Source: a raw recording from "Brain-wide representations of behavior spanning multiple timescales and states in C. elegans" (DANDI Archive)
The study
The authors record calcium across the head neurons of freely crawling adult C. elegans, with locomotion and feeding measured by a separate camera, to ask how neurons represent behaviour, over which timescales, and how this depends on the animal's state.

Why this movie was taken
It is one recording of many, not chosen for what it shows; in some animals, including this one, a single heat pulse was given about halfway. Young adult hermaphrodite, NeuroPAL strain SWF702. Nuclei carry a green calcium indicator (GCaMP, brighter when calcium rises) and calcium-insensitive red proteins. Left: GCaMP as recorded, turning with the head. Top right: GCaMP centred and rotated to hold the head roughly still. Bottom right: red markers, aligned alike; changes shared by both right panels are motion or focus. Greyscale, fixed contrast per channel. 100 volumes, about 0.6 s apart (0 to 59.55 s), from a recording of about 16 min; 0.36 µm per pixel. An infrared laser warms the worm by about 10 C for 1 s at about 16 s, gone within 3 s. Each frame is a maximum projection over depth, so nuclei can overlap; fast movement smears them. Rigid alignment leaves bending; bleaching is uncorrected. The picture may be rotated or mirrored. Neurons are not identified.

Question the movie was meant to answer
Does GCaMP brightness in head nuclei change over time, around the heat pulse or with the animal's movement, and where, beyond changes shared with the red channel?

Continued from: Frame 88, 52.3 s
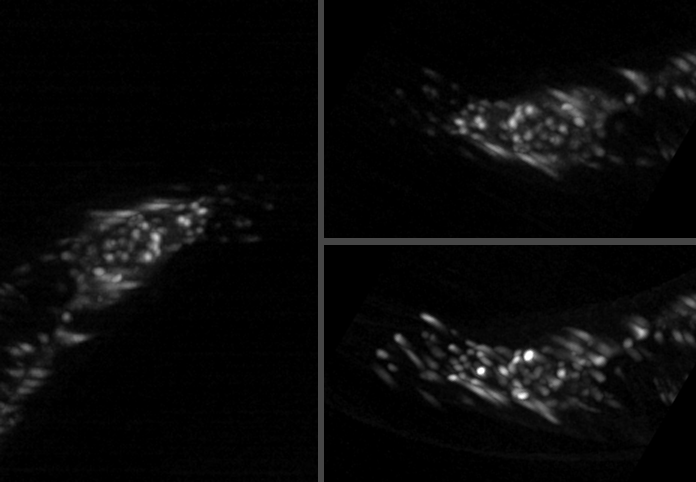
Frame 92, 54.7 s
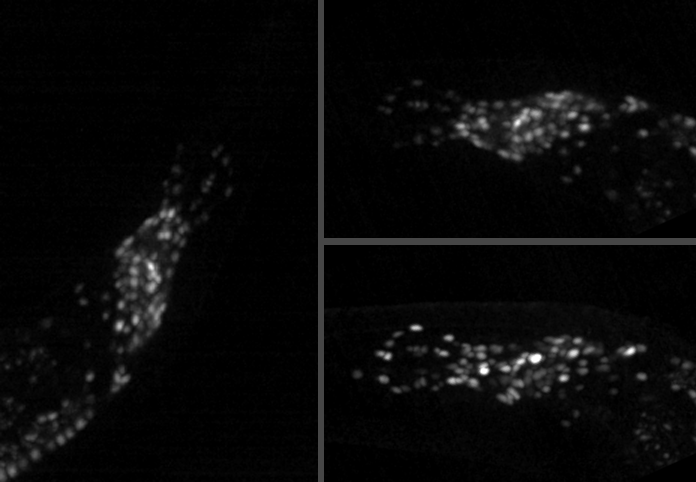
The backing worm unwinds its probable ventral bend and begins curving its trunk the opposite way. The trunk is nearly straight behind the ganglia by 52.9 to 53.5 s and bows away from its earlier side by 54.1 to 54.7 s, while the neck stays concave until 53.5 s and then straightens. The nuclear file now follows the outer edge, as expected if that side's muscle lengthens while the opposite side contracts. The rear changes first, as expected for bends running toward the head in the backward crawling that the locomotion record shows.

The elongated pair behind the gap probably regains some calcium: it brightens a little at each step from 52.3 s, and part of it is the brightest GCaMP feature by 54.1 to 54.7 s, when its neighbours are sharp too. Sharpness alone no longer explains its prominence. The brightest red nucleus beside it shows no matching gain, but rotation and overlap could contribute. The gain follows the return to backing, and the pair was high in earlier reversals, so a link to that state is likely. The edge neuron away from the file is now near its neighbours. One bright nucleus remains farther back, yet it cannot be securely matched to the persistent neuron. Nose nuclei are still faint despite clear red.

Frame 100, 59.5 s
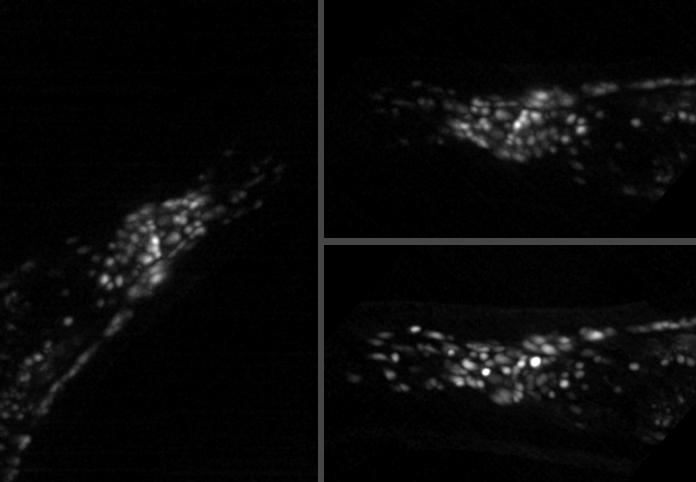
The worm reverses its trunk curvature while still backing, by the locomotion record, until 59.0 s, and the pair behind the gap goes on gaining calcium about 40 s after the heat pulse. The trunk's bend away from the nuclear file relaxes by 56.5 to 57.1 s; it then curves toward the file by 57.7 to 58.9 s and is straighter again at 59.5 s. Probable ventral muscle therefore shortens, then eases. Too little trunk is in view to follow a bend along the body.

The pair remains the brightest GCaMP feature in both postures and is about a quarter brighter at the end than at 54.1 s, supporting its regained activity and arguing against a bend signal. Its broader look at 57.7 to 58.9 s is probably overlap, since it narrows again. A nucleus farther back also stays bright, but extra brightness along the file-side edge accompanies crowding and streaking in red, so no calcium rise is established there.

Across the movie, calcium changes were selective; the only abrupt head-wide GCaMP change was the brief dimming with the warmth. The pair was high in the reversals before and after heating and low in the long forward run, so much of what followed the pulse tracked the direction of crawling and need not be a direct heat response.

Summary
The head ganglia of C. elegans hold sensory, inter- and motor neurons that convert stimuli and internal state into crawling. Nuclear GCaMP follows their calcium with a lag.

By the locomotion record the worm backed slowly (0 to 4.2 s and 5.4 to 8.4 s), went forward, reversed from 16.8 to 33.1 s just after the pulse, ran forward, and backed again from 50.5 to 59 s. It hardly fed even before heating. The pair behind the label-free gap, probably the nerve ring, was bright in the early reversals, weaker in the first forward bout, brightest in the heat-evoked reversal, lost about half its light by the mid-forties, and recovered as the worm backed again. A mid-ganglion neuron did the opposite: it was high from about 12 to 16 s and 38 to 44 s, both forward. A neuron near the edge away from the nuclear file, probably dorsal, rose as each forward bout began, and another on that edge, by the gap, rose from 38 s and faded from 49 s. Two file-side neurons rose late in the long reversal and fell after it ended. An anterior cluster and an edge neuron by the gap faded in the first seconds.

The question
Yes, selectively, and most clearly with movement. The best cases beyond red are the pair behind the gap (reversal), the mid-ganglion and far-edge neurons (forward), and the file-side pair (late reversal). None simply followed bending. GCaMP also dipped head-wide at 16.8 s by about two fifths and recovered by about 18.6 s, with little change in total red. Other heated worms show such a dip and unheated worms do not, so it is probably weaker indicator fluorescence in the warmth, not a calcium fall. No response specific to heat can be separated: the pulse coincides with a reversal, and the pair also rose without further heating. Rotation, overlap and saturation of the brightest nuclei remain limits without tracked GCaMP/red ratios.

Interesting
1. The pair behind the gap behaves like a reversal-state signal. Known reversal neurons such as AVA are active during backing (PMC8439659), and in an unheated worm a group behind the gap also brightens in a spontaneous reversal. Confidence is moderate, because strong red label lies beside it. NeuroPAL identification and repeated pulses in forward-moving and backing worms would test it; silencing would show whether these neurons sustain the escape.

2. The far-edge neuron by the gap, probably dorsal, peaked about 9 s after forward movement resumed, and a thin process ran tailward from it. RID, which sustains forward runs, sits there and behaves this way (PMC5120884). Its calcium rise is fairly secure, its identity a guess. A similarly placed nucleus is brighter in forward movement in another heated worm. NeuroPAL colours would settle it.

3. The file-side neurons became active about 7 s into the reversal and fell after it ended, although a bend toward the file was then deepening. They might help end the escape or set the next heading. In an unheated worm, file-side edge nuclei also brightened during a spontaneous reversal, so heat is not required for that kind of activity. Aligning them to many reversal ends, then inhibiting them, would test this.

Nose nuclei were faint in GCaMP by 27 s and stayed so, but one had faded by 5 s and another brightened before the pulse and faded after it, so a lasting heat effect is not shown.

